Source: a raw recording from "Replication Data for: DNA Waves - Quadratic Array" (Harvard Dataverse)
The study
The authors push solutions of purified, stained DNA by pressure through a square array of fixed micropillars (pitch about 18 µm). There are no cells or enzymes. DNA length (1 to about 166 kbp), concentration, buffer and pressure vary between recordings.

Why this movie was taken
It is one of a pressure series with the same sample (10, 25, 50, 300 and 2000 mbar among those listed); nobody chose it for what it shows. Here: 5 kbp DNA, 422 ng/µL, 5x TE with beta-mercaptoethanol (inferred 3%), nominally 50 mbar; when pressure was switched on or off is unknown. Widefield fluorescence, 10x, one panel, mid-array (inferred). Grey is DNA-bound dye (YOYO-1); brightness roughly follows local DNA amount and illumination. Pillars and walls are dark. About 1.60 µm/pixel (inferred), field about 819 µm. 225 consecutive raw frames, 101.7 ms apart, 100 ms exposure, 48.53 to 71.32 s of a 120 s recording. Contrast is fixed, gamma 0.8, not comparable with other movies. Flow direction along the channel is not recorded; fluid may pass several pillars between frames, and single molecules are not resolved.

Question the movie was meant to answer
How is DNA fluorescence distributed among the pillars at this pressure, and does it change over time?

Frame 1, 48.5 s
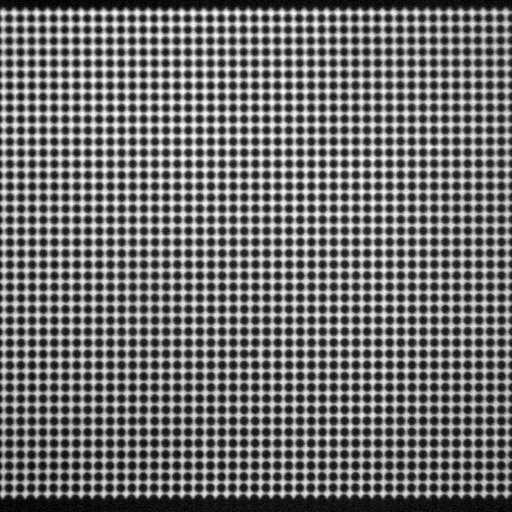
The system is a solution of stained 5 kbp DNA near the point where coils begin to overlap, pushed by pressure between rigid pillars that bend its streamlines. Each molecule has a contour length of about 1.7 µm, slightly longer with sparse YOYO-1, but at rest should coil to a few tenths of a micrometre, much smaller than the gaps (about 4 µm in arrays of this design, PMC10893274). Scaling published overlap concentrations puts 422 ng/µL at roughly 0.7–1.7 times overlap (my estimate from PMC9611613 and PMC10893274), so neighbouring coils touch or slightly interpenetrate but should be hardly entangled. Flow past pillars shears coils; chains this short should recoil within milliseconds to tens of milliseconds. In other work, longer DNA at high concentration forms waves of DNA concentration in such arrays (PMC10603618). The recording tests whether this sample does so at nominally 50 mbar.

For now DNA fills the array almost evenly, with no sharp depleted zones, dense bands or pillar-attached strands. YOYO-1 signal peaks in the open spaces between four pillars and falls in the narrow gaps, as expected from geometry and 10x blur without any real accumulation. Lanes parallel to the side walls look very slightly brighter than the cross gaps, which could reflect geometry, optics or a little DNA redistribution. The gentle dimming toward one wall may be illumination, a sideways difference in DNA concentration, or both. One frame cannot show whether the solution is flowing, and 100 ms averaging could hide faster fluctuations.

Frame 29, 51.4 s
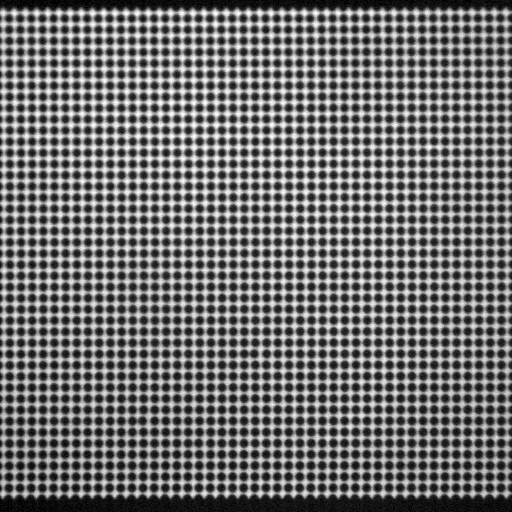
The DNA solution is flowing slowly along the lanes while staying evenly spread. A faint mottling of the YOYO-1 signal, roughly a quarter of a percent in strength, moves one way parallel to the side walls at about 25 µm/s over these 2.9 s. It probably reflects random local crowding of coils, which serves as a weak natural tracer. No waves, depleted zones or dense bands appear, and larger differences between frames are noise.

At that speed a coil takes about 0.7 s to pass one pillar spacing, far longer than its expected recoil time, so stretch gained at one pillar should be gone before the next. This favours slow flow with nearly relaxed coils over strong stretching that leaves no trace. Diffusion of a few micrometres in this time (my estimate) could not erase bands several pillars wide. The slightly brighter lanes and the dimming toward one wall also persist. The lanes fit geometry or optics, but the dimming is probably only partly illumination: in recordings of the same array at other pressures, the pattern along the lanes is the same while the wall-to-wall profile differs by several percent, so part of it is probably a steady sideways difference in DNA concentration. YOYO-1 signal shows no loss.

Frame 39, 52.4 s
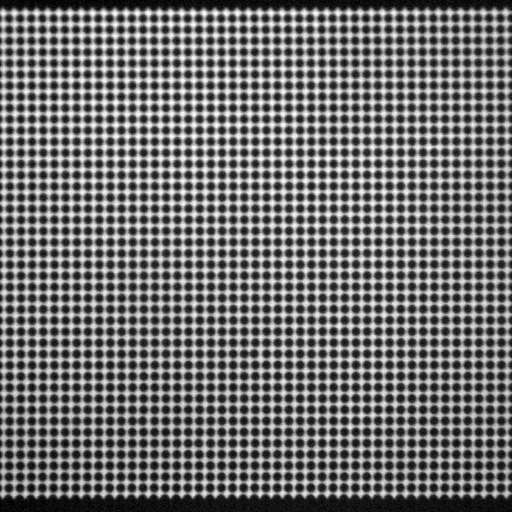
The DNA solution keeps creeping along the lanes, at roughly 20 µm/s, without changing its overall distribution over this second. The short chains stay evenly shared among the pores, and even where the frames differ most, the differences are no larger than noise from one frame to the next. No dense or depleted patch appears in one pore and then in its neighbours, as a strong travelling concentration wave would require.

This narrows what could be hidden. A band about 100 µm wide moving slower than roughly 1 mm/s would shift by no more than its own width during an exposure, so it should remain recognisable if its contrast exceeded the noise. Anything simply carried by this flow would move only about 2 µm per exposure and would be blurred very little. Weaker or narrower fluctuations could still be lost in noise. At such a speed coils should be only slightly deformed as they pass each pillar, so the evenness argues against strong redistribution and fits a slow, nearly relaxed flow.

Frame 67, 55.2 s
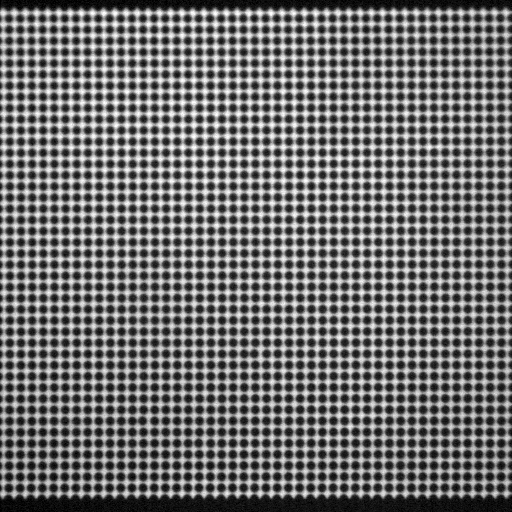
The 5 kbp DNA again stays evenly distributed over these 2.8 s while the solution drifts along the lanes at about 20 µm/s, with no enriched or depleted pores beyond the frame-to-frame noise and no net loss of YOYO-1 signal.

One small irregularity offers a local test. In the half of the array nearer the dimmer wall, one pillar stands nearly 2 µm out of line along its lane, so the gap on one side of it is narrower and darker while the gap on the other side is wider and brighter. Nothing needs to be lodged there: the solution is simply redistributed between a narrowed and a widened space, and a few other pillars are displaced by 1–1.5 µm in the same direction. Because both gaps lie between successive pillars along the flow, the open lanes beside them stay clear, so this is only a weak test of snagging. The adjoining pores differ from the rest by only a few percent, as their changed shape would predict, and no trail of altered signal extends from them. Coils much smaller than even the narrowed gap should pass without being held.

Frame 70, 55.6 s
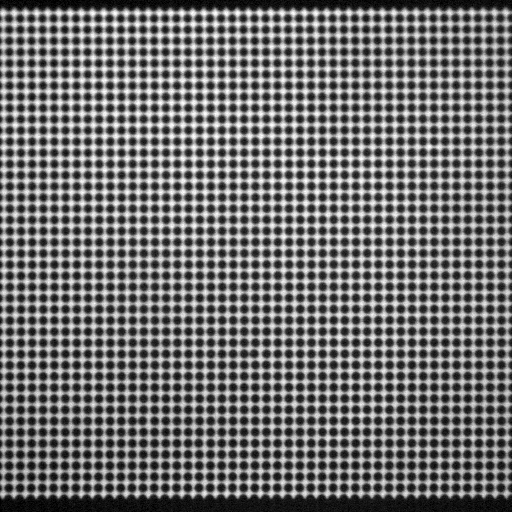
The DNA solution did not visibly redistribute over this roughly 0.3 s. The short chains remain evenly shared among the pores in every consecutive exposure, and no pore brightens or dims in a way that lasts or passes to its neighbours. Because almost no time is skipped here, a strong, broad surge or gap in DNA lasting a few hundred milliseconds should have appeared, unless it was too weak to rise above the noise.

Even in these few exposures the faint mottling shifts along the lanes, at a rate consistent with about 20–25 µm/s, so the solution moves only some 7 µm, less than half a pillar spacing. The displaced pillar and its narrowed gap stay in place throughout, as a fixed flaw of the array should, and DNA neither piles up beside it nor thins out around it. The simplest reading is that the flow is slow enough for any slightly deformed coil to relax well before it meets another pillar.

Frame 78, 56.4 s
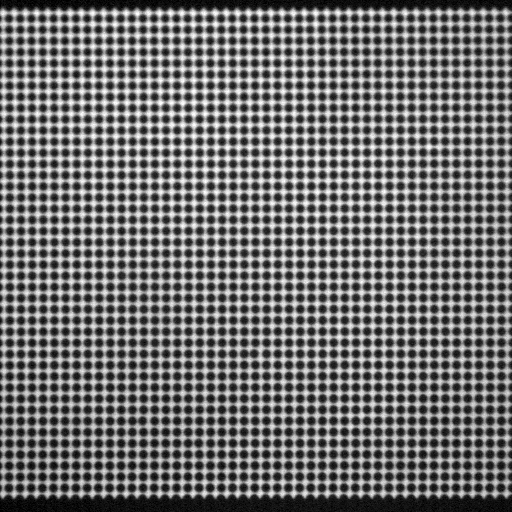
The DNA solution stayed evenly distributed over these 0.8 s. Where the frames differ most, the pores brighten and dim only as much as neighbouring exposures do, and no enriched or depleted patch lasts or moves from pore to pore.

The likely reason is a balance of rates. Elastic stress builds up only if chains are deformed again before they recoil. If a 5 kbp coil at this concentration relaxes in about 10 ms (my estimate, uncertain between about 2 and 30 ms), fluid would have to travel at roughly 2 mm/s to cross one 18 µm pitch in that time, or at a few tenths of that if the narrow gap of about 4 µm (PMC10893274) sets the deformation. The faint mottling shows the solution moving along the lanes at only about 25 µm/s, so a coil spends some 0.7 s on each pitch and should forget one pillar long before meeting the next. Slow flow and quick recoil therefore act together, and the even YOYO-1 signal is what this balance predicts.

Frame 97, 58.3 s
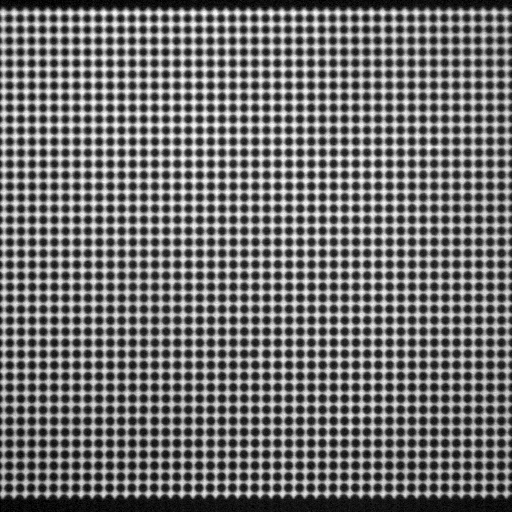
The DNA solution flows on along the lanes at about 20 µm/s with no abrupt change over these 1.9 s. The 5 kbp chains remain evenly shared among neighbouring pores, any brightening or dimming stays within the flicker between exposures, and no DNA gathers at the displaced pillar.

With almost 10 s now covered, a very slow change can be separated from the flicker by averaging whole lanes: the middle lanes have gained about 0.15% in YOYO-1 signal relative to lanes nearer both walls. Diffusion could not move DNA over hundreds of micrometres in this time, so the solution arriving along each lane is probably changing slightly.

Diffusion does test the scale of a single pore. At roughly 1–2 µm²/s (my estimate), a coil would wander several micrometres, approaching the distance from a lane to the neighbouring cross gap. A small DNA excess left over in the lanes should have started to fade, yet their slightly higher signal, less than 1%, looks the same. That favours geometry or optics, although flow could keep renewing a weak enrichment.

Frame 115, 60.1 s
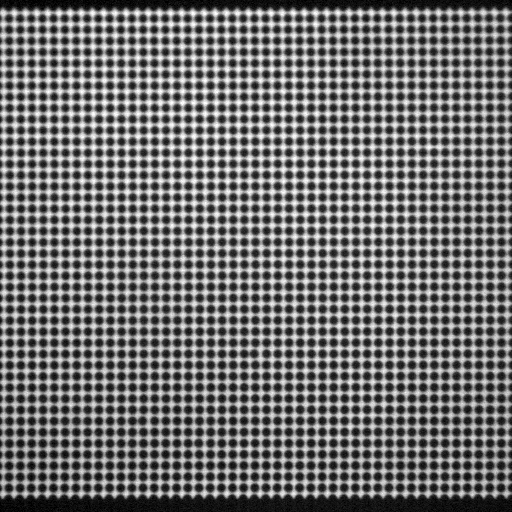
The DNA solution did not visibly redistribute over these 1.8 s as it moved along the lanes at about 25 µm/s. The 5 kbp chains stay evenly shared among the pores, and even where the frames differ most, brightening and dimming are no larger than the flicker between exposures, with no patch passing from pore to pore.

The side walls offer another comparison. In other work, polymers stretched by shear near a wall can drift away from it, leaving a depleted layer. Here the pores bordering both walls are about 3–5% brighter than pores a few lanes further in, probably because the space beside a wall has a different shape, and this margin neither widens nor fades visibly. For coils this small, any depleted layer would probably be about a micrometre or less, too thin to resolve at 10x, so this rules out only broad migration across the array. With coils passing this slowly they should be barely stretched, and little migration is expected.

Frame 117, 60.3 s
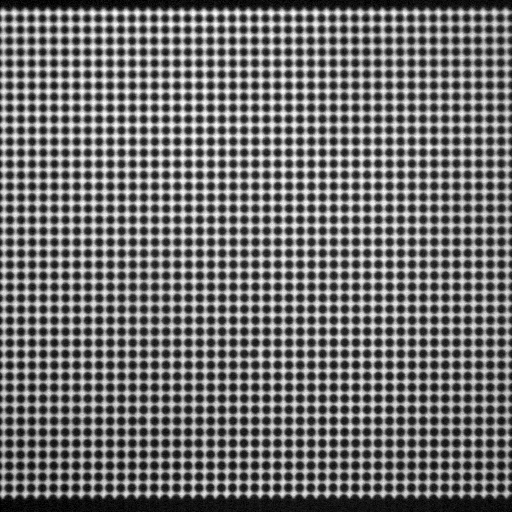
The DNA solution did not visibly change over these 0.2 s, too short for its slow drift along the lanes to be resolved. In three consecutive exposures, the 5 kbp chains remain evenly shared among the pores. The slight brightening and dimming where the frames differ most neither lasts nor passes to neighbouring pores.

Molecule numbers help explain what this flicker is. At 422 ng/µL there should be roughly 80 molecules per cubic micrometre, so a pore would hold about 100,000 in a channel about 11 µm deep, the depth reported for arrays of this design (PMC10893274). Random comings and goings of that many coils would change a pore's DNA content by only about 0.3%, probably less because crowded, like-charged chains resist being compressed together. The flicker of 0.7–1% per pore is therefore mostly photon and camera noise, although a small part could be such random crowding carried along by the flow. A strong enriched or depleted patch would need many chains to move together, and no such collective movement is visible here.

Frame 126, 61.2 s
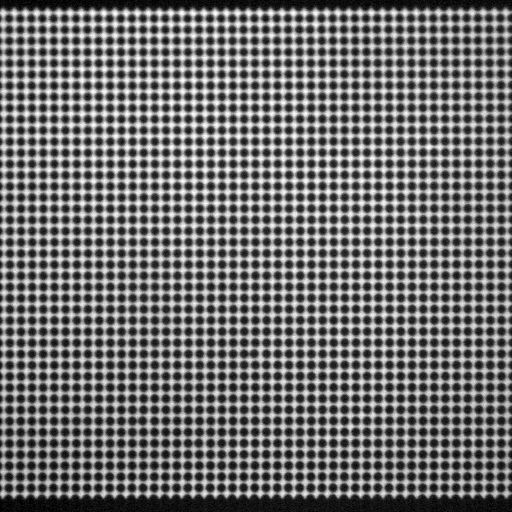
The DNA solution did not visibly redistribute over these 0.9 s. The 5 kbp chains stay evenly shared among the pores while moving along the lanes at roughly 20 µm/s, and where the frames differ most, the differences are no larger than the flicker between exposures and do not pass from pore to pore.

The light itself could alter this system. In other work, excited YOYO-1 helps generate reactive oxygen that bleaches the dye and nicks DNA, and beta-mercaptoethanol is added to slow both. YOYO-1 signal shows no loss after nearly 13 s and has even risen by about 0.3%, which fits good protection. Replacement explains only part of this, because at this speed about a third of the field has been refilled since the first frame. The tiny rise could be lamp drift or slightly more concentrated DNA arriving. Steady signal does not prove that chains stay intact, because fragments would keep their dye and shine almost as brightly. Breakage would only shorten the recoil time, making collective stress less likely.

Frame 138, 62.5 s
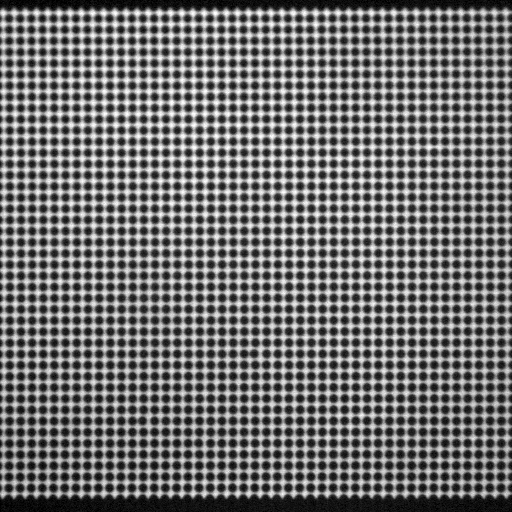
The DNA solution did not visibly redistribute over these 1.3 s. The 5 kbp chains stay evenly shared among the pores while drifting along the lanes at about 25 µm/s, and even where the frames differ most, no enriched or depleted patch outlasts the flicker or passes to a neighbour.

The evenness also bears on how the chains interact. DNA is strongly negatively charged, and 5x TE should screen that repulsion to within about 1–2 nm (my estimate) without making chains attract. Its EDTA also binds divalent metal ions, and in other work it takes multivalent cations or crowding agents to condense DNA. No bright clumps appear in the pores or beside the displaced pillar, which fits mutually repelling coils that resist local crowding. The only mottling is a faint one, a fraction of a percent, moving with the flow, which is about what random placement of separate coils would give. Aggregates too small or dim for 10x could be missed.

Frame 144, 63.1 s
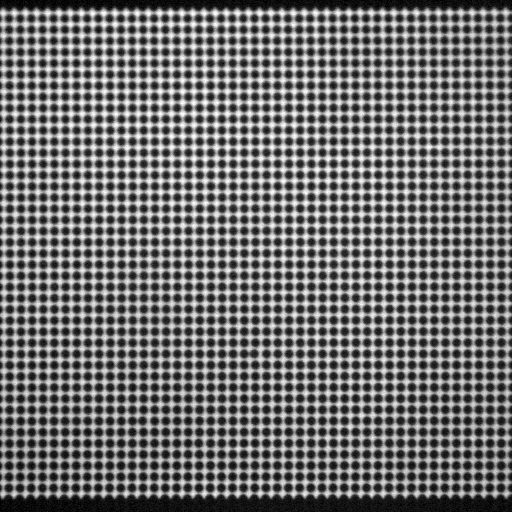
The DNA solution did not visibly redistribute over these 0.6 s. The 5 kbp chains stay evenly shared among the pores, and even where the frames differ most, no pore brightens or dims beyond the flicker between exposures or passes a change to its neighbours. No DNA gathers at the displaced pillar.

The steadiness over 14.6 s also bears on what lies upstream. Replacing everything in this 819 µm field since the first frame would take an average of about 56 µm/s, but the mottling moves along the lanes at only 20–25 µm/s, so less than half of the field has been refilled. The part that has been refilled carries a similar amount of DNA. Over that stretch, pillars upstream are neither holding DNA back nor releasing it in pulses strong enough to see, as expected for coils far smaller than the gaps that stay nearly relaxed between pillars. The rest of the field still holds much of the original solution, so it says little about the array further upstream.

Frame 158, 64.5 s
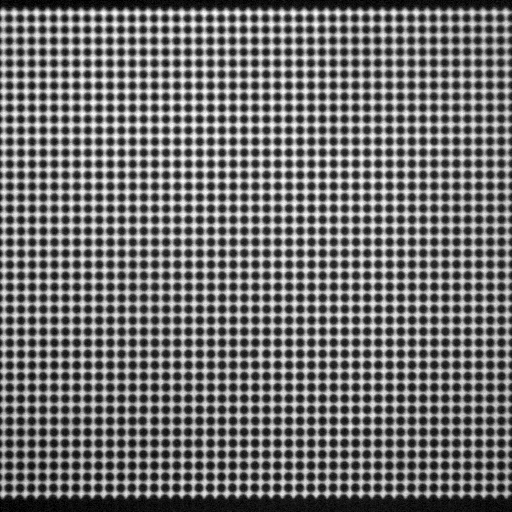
The DNA solution did not visibly redistribute over these 1.4 s as it moved along the lanes at about 25–30 µm/s. The 5 kbp chains stay evenly shared among the pores. Even where the frames differ most, no brightening or dimming outlasts the flicker between exposures or passes to a neighbouring pore, and no DNA gathers at the displaced pillar.

The small scale and slow speed explain why evenness is the default. In gaps of about 4 µm (PMC10893274), viscous forces at this speed should exceed inertial ones about ten-thousand-fold (my estimate), so ordinary turbulence or vortex shedding behind pillars is not expected. Only the DNA itself could make the flow unsteady, by storing elastic stress as it stretches along curved streamlines, and redistribution would also have to overcome the chains' resistance to crowding. Short coils that recoil in milliseconds while taking more than half a second to pass each pillar should supply almost no such stress.

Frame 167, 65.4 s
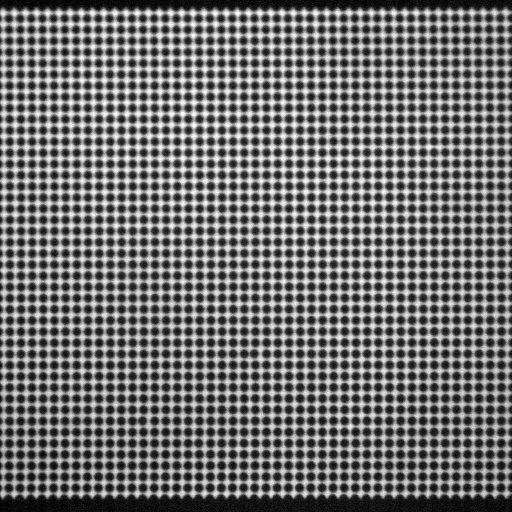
The DNA solution did not visibly redistribute over these 0.9 s while flowing at about 25 µm/s along the lanes. The 5 kbp chains stay evenly shared among neighbouring pores, and even where the frames differ most, brightening and dimming remain within the flicker between exposures, with nothing passing from pore to pore.

The 16.9 s covered so far span more than a thousand coil relaxation times, if each takes about 10 ms (my estimate). With the speed steady, any stress the chains carry should have settled long ago, so this is not a slow start to wave formation. The state is not perfectly fixed, however: averaged over whole lanes, the middle of the array has gained about a quarter of a percent in YOYO-1 signal relative to lanes nearer the walls since the start. That gradual change runs the length of the lanes and does not oscillate, so a slowly changing inflow is a more likely cause than elastic waves. Material slowly collecting on pillars is not visible here.

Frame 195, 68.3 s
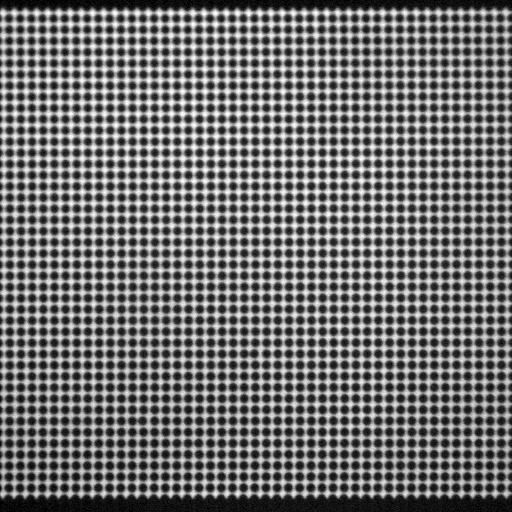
The DNA solution did not visibly redistribute over these 2.9 s. The 5 kbp chains drift along the lanes at about 24 µm/s and stay evenly shared among the pores; even where the frames differ most, the pores only flicker from one exposure to the next, with no strongly enriched or depleted patch lasting or moving to a neighbour. No DNA gathers at the displaced pillar.

Chain length is probably central to this stability. In other work, the relaxation time of dilute DNA rises roughly as length to the power 1.6–1.7, and 48.5 kbp DNA at a similar concentration relaxes in 1.4 s (PMC10893274). By that scaling, a 166 kbp chain would recoil about 300 times more slowly than these, taking seconds rather than about 10 ms (both my estimates), and more slowly still once entangled. Even at the speed seen here it could stay stretched past several pillars, whereas a 5 kbp coil forgets each one. The same authors report no waves when the contour length is shorter than the pillar row spacing (PMC10893274), and at 1.7 µm these chains are ten times shorter. The evenness fits that expectation but does not test it, since only one length is seen.

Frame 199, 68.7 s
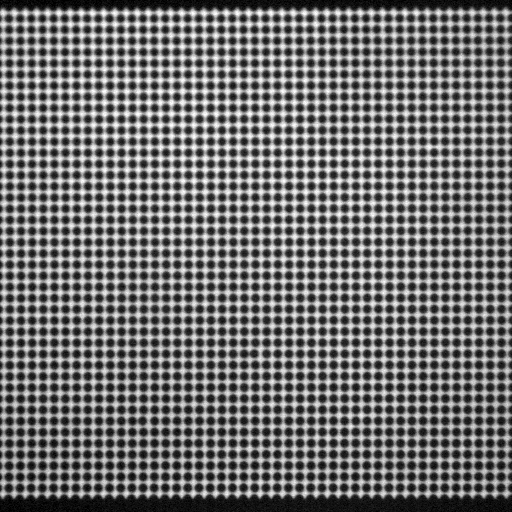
The DNA solution did not visibly change over these 0.4 s. In five consecutive exposures, the 5 kbp chains stay evenly shared among the pores. Even where the frames differ most, the slight brightening and dimming reverses from one exposure to the next and does not pass to neighbouring pores.

The pressure series could test whether slow flow is what keeps coils relaxed. If speed rises in proportion to pressure, coils at 2000 mbar would move at about 1 mm/s and meet a pillar every 20 ms or so, comparable with their recoil time, and more often still if the solution thins under shear. Fast flow could then deform chains again before they relax. Nominal pressure is not a safe guide to speed, however: the same mottling moves at roughly 100 µm/s in the recording labelled 10 mbar and only about 4 µm/s in that labelled 25 mbar, so speed should be measured in each. If redistribution appeared only in faster flow, it would support recoil between pillars as the reason for the evenness here, whereas persistent evenness would suggest that chains this short store too little elastic stress.

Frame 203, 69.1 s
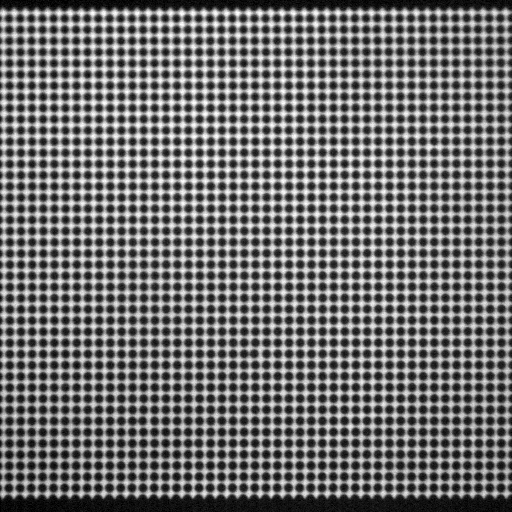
The DNA solution did not visibly redistribute over these 0.4 s. In five consecutive exposures, the 5 kbp chains stay evenly shared among the pores, and even where the frames differ most, the slight brightening and dimming neither lasts nor passes to neighbouring pores.

The square array itself offers sheltered places where DNA could collect. The solution runs along the lanes parallel to the side walls, while the cross gaps between successive pillars hold nearly still fluid: pooling many exposures, the faint mottling advances about 25 µm/s along lane centres but hardly at all in the cross gaps. Stretched chains that drifted across streamlines could gradually fill or empty these pockets. Their YOYO-1 signal relative to the lanes stays steady, so no such exchange is visibly progressing. At this speed coils should be nearly relaxed and drift little, and diffusion across a few micrometres would even out small differences within seconds (my estimate), so pockets and lanes should hold similar DNA.

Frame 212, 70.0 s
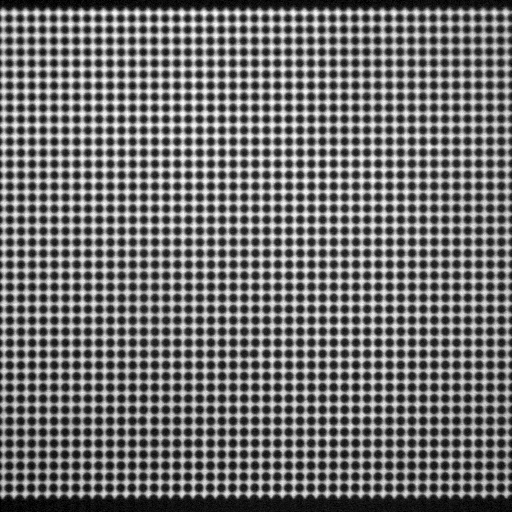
The DNA solution did not visibly redistribute over these 0.9 s. The 5 kbp chains stay evenly shared among the pores as they drift along the lanes at about 25 µm/s, and even where the frames differ most, slight brightening and dimming comes and goes between exposures without lasting or passing to a neighbouring pore.

This evenness applies to DNA added up through the channel depth. Widefield YOYO-1 signal collects light from much of that depth, so chains drifting from the floor and roof toward mid-depth, as stretched polymers can in other work, could leave each pore's total nearly unchanged. The steady signal therefore argues against strong movement of DNA between pores but says little about vertical layering. The flow itself must be layered, slowest at floor and roof, which is probably part of why the mottling smears out as it travels. Any layering of the DNA is probably slight, because coils this small in flow this slow should be hardly stretched and resist crowding.

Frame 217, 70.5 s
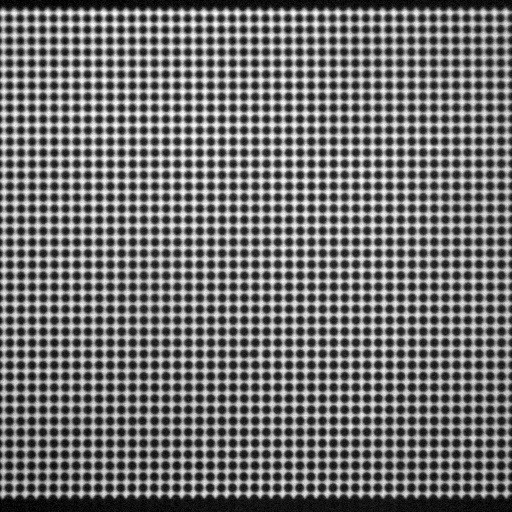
The DNA solution did not visibly redistribute over these 0.5 s. The 5 kbp chains stay evenly shared among the pores, and even where the frames differ most, slight brightening and dimming does not last from one exposure to the next or pass to neighbouring pores.

How the dye sits on DNA suggests a way to see the stretching that this evenness leaves hidden. In other work, YOYO-1 lies between base pairs with its absorbing axis roughly across the helix, so chains aligned by flow absorb and emit polarised light. Polarised imaging of longer DNA in such arrays shows little alignment in slow flow and much more in fast flow (PMC10893274). It could therefore detect coils extending around pillars even when the local DNA amount stays constant. Here, with polarisation presumably not analysed, alignment should alter brightness only modestly, and a constant degree of it would blend into the fixed pattern. The steady signal argues against large swings in alignment, and with the solution creeping along the lanes at a few tens of micrometres per second I would expect almost none.

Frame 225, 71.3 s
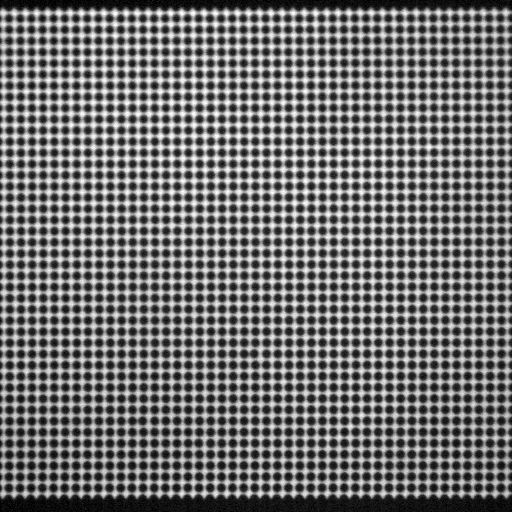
The DNA solution did not visibly redistribute over this last 0.8 s. The 5 kbp chains stay evenly shared among neighbouring pores, slight brightening and dimming does not outlast the flicker between exposures, and no DNA gathers at the displaced pillar. Over the whole 22.8 s the solution crept along the lanes at a steady 20–30 µm/s, refilling about two thirds of the field, and no waves, sharp bands or retention appeared. The one lasting change is very small: the middle lanes gained about 0.3% in YOYO-1 signal relative to lanes nearer both walls, along the whole visible length, probably because the arriving solution changed slightly.

Coil relaxation remains an estimate. Dilute 48.5 kbp DNA near 0.1 s in other work scales to about 2 ms for 5 kbp, while 1.4 s for that DNA at a similar concentration (PMC10893274) scales to about 30 ms, probably too long for chains that barely overlap. Either way, a coil has more than half a second on each pitch, many times its recoil time, so collective stress should not build up in this recording. Coil stretching itself was not seen.

